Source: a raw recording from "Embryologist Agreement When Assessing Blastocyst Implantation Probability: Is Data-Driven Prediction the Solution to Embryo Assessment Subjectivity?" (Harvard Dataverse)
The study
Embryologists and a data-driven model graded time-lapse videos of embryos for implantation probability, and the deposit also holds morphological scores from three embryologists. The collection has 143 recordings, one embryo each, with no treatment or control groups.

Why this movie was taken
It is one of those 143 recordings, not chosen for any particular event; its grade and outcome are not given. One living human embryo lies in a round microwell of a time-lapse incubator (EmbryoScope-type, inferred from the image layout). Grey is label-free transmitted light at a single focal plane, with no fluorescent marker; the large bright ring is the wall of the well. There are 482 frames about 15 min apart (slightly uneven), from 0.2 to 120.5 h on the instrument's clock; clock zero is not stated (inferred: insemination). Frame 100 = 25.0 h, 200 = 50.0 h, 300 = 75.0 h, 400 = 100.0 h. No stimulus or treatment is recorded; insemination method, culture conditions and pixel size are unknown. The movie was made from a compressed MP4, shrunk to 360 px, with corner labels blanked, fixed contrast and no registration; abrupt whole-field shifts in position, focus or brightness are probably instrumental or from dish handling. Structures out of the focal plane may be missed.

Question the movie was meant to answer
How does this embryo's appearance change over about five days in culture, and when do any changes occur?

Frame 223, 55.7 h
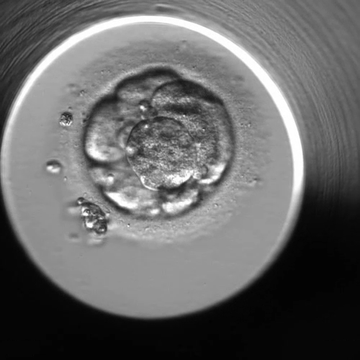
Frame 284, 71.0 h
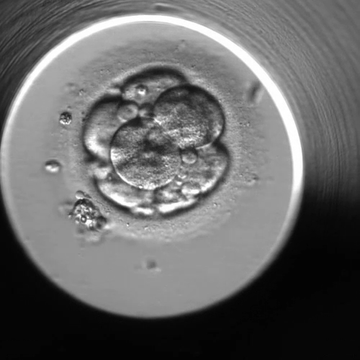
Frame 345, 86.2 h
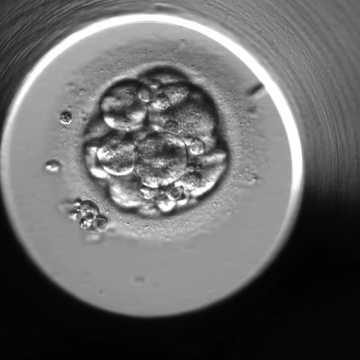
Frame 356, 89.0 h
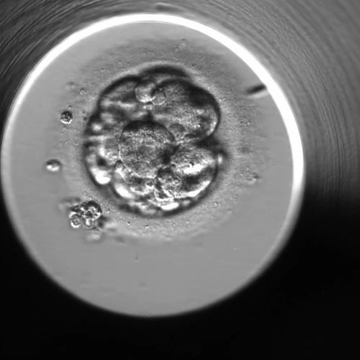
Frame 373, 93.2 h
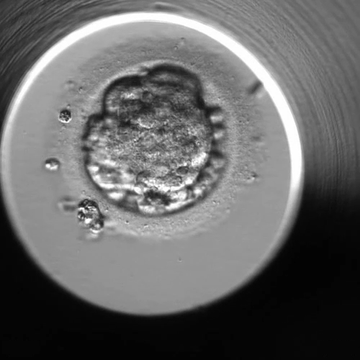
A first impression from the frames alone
The cell left out of compaction may be a blastomere that stopped dividing at the eight-cell stage. Seen: a pale dome appears at this end around 53.7–55 h, remains there through the long pause, and a similarly placed pale dome is present at 79–93 h. At 96.2–99.7 h the crescent outside the smooth mass lies in the same place, and its visible width is roughly that of the earlier dome, while neighbours have become smaller. Inference: one lineage may have arrested early and therefore failed to join the morula. Other work links exclusion to abnormal or arrested cells, but chromosomes and continuous identity are not shown here. At 103.2 h the pale region looks two-lobed, so a late division or a dent made by the mass is possible.

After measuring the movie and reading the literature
Cell left outside the morula probably kept dividing
In one human embryo, the cell left outside when the others compacted belongs to a lineage that seems to have split at about 78 and 102 hours, so the idea that it stopped dividing at the eight-cell stage is not supported, although nuclei could not be seen to prove the divisions.

No nuclei can be seen in this single focal plane, and other planes and chromosomes were unavailable, so the divisions below are inferred from shape.

A human embryo normally pulls its cells into a smooth ball on day 4. Here one pale body stays outside the ball at about 96-102 h, and the first reader suggested it was a cell that stopped dividing at the eight-cell stage.

The body is real. A pale dome is born between frames 214 and 215, when a blastomere splits, and sits there through a long quiet period. A dome in the same place at 79-93 h leads into the crescent; its left edge stays at 251-259 degrees from frame 316 to 376. After 380 the automatic edge jumps, and continuity rests on viewing.

Arrest is not supported. From frame 303 to 318 the dome rounds up, stretches left into one long outline, and is notched at frame 312; a new cell then lies beside it. Its visible arc falls from 66 degrees (frame 300) through 58 (310) to 47-52 (316-322). Around frame 410 a similar sequence follows: contraction, extension over empty space, two lobes with a cleft. Change in this sector at 312 and 410 (6.5 and 7.9 robust SD) is as strong as at the visible birth split at 215 (5.8), with no listed peak on the right side. That index is not specific: it reaches 7.1 at frame 465 without a known split, and the left sector changes at the same times. I use it only for timing.

The main rival is that the left neighbour alone divided at frames 311-316 and squeezed the dome. Only one extra cell is strictly visible, part of the narrowing precedes the notch, and that neighbour elongates too. I give it about 18%. The later two-lobed shape may also be a dent (about 30%). Both events being divisions of this lineage is about 55% likely; at least one split before the crescent formed is about 75%. The quiet period is shared with other visible cells. The crescent does not keep the dome's width; it widens to 71-85 degrees.

Of three other movies, one (ECGF_391) shows clear outside cells, one of which apparently divides while the mass loosens. The other two show bodies that may be cells or fragments and could not be followed. None shows arrest; this is too few to generalise.

Excluded cells are ordinary: 153 of 281 morulae were partly compacted in PMC9883889. Excluded cells with abnormal chromosomes have been traced back to abnormal mitoses (PMC5575028). The source paper could not be opened; its record does not mention exclusion. What remains is one likely example of an excluded lineage that kept dividing slowly; its cause is untested.

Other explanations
1. Left neighbour alone divided at 311-316 and squeezed the dome (about 18%). For: two visible cells became three, and the left cell elongates at 313-314 before the lower-left cell is distinct. Against: at 312 the left cell is a separate rounded body below a dome-derived outline with its own furrow. Under this rival the dome could be undivided from 55 to 93 h.
2. Arrest from the eight-cell stage through 108 h, needing neither split (about 8%). For: long quiet period, frames 235-308. Against: both events; and other visible cells are quiet in the same period, so it is not special to this one. An exact count of eight cells was not made because cells overlap.
3. The two lobes at 103 h are a dent from the moving mass or another cell entering the plane (about 30% for that event alone). For: left sector changes too at 410 and the mass moves. Against: contraction, then extension over empty space, then a cleft.
4. Crescent is a different cell or an acellular fluid remnant (about 12%). For: right edge hidden until about frame 374, neighbours divide at 357-360, and the finder loses the left edge after 380. Against: left notch at 251-259 deg through frames 316-376, dark rim and internal texture.
5. Instrument jump, focus shift, compression or missing frames (under 3%): right sector shows no listed peak at 312 or 410, every source frame is kept, and no averaging was done. The single focal plane is a real limit: it can hide a cell or make overlap look like a furrow.

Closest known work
Nearest opened: PMC9883889 (passages). It defines partial compaction with excluded or extruded blastomeres in EmbryoScope videos; 153 of 281 morulae partial, 83 with exclusion only; linked to poorer grade and more mosaicism. Same: a cell excluded from a time-lapse morula. Differs: the passages read do not give division histories of single excluded cells. Left as new: only one likely example of an excluded lineage still dividing.
PMC5575028 (passages): excluded cells often had chromosome loss; in some embryos abnormal later mitoses were traced to cells that failed to join at compaction. This already includes lineage tracing of excluded cells. Differs: chromosomes measured there, none here.
PMC10772106 (passages): partial compaction in 319 of 835 blastocysts, proposed self-correction; affected blastomeres after direct unequal cleavage said generally to arrest. This supports the first reader's lead in general, not in this embryo.
PMC7571684 (passages): blastomeres dividing early in the 8-to-16 round more often reach the inner cell mass. Differs: not about exclusion.
PMC13124717 (not opened, abstract only): compaction pattern and live birth.

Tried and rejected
Equal visible width as evidence of identity: rejected, arc is 66, then about 47-52, then 71-85 deg. Drift or focus jump as cause of the 312 and 410 changes: not supported. Change index as a division detector: rejected, because it also peaks at 232, 357, 453 and 465; used for timing only. Area segmentation of the dome was not attempted because its inner edge is hidden. The notch finder misses the right edge intermittently (for example frame 340) and the left edge after 380. Fate of the two lobes after frame 440 could not be resolved. Other focal planes and the remaining 139 recordings were not available, so the proposed comparison of excluded and included cells was not done.

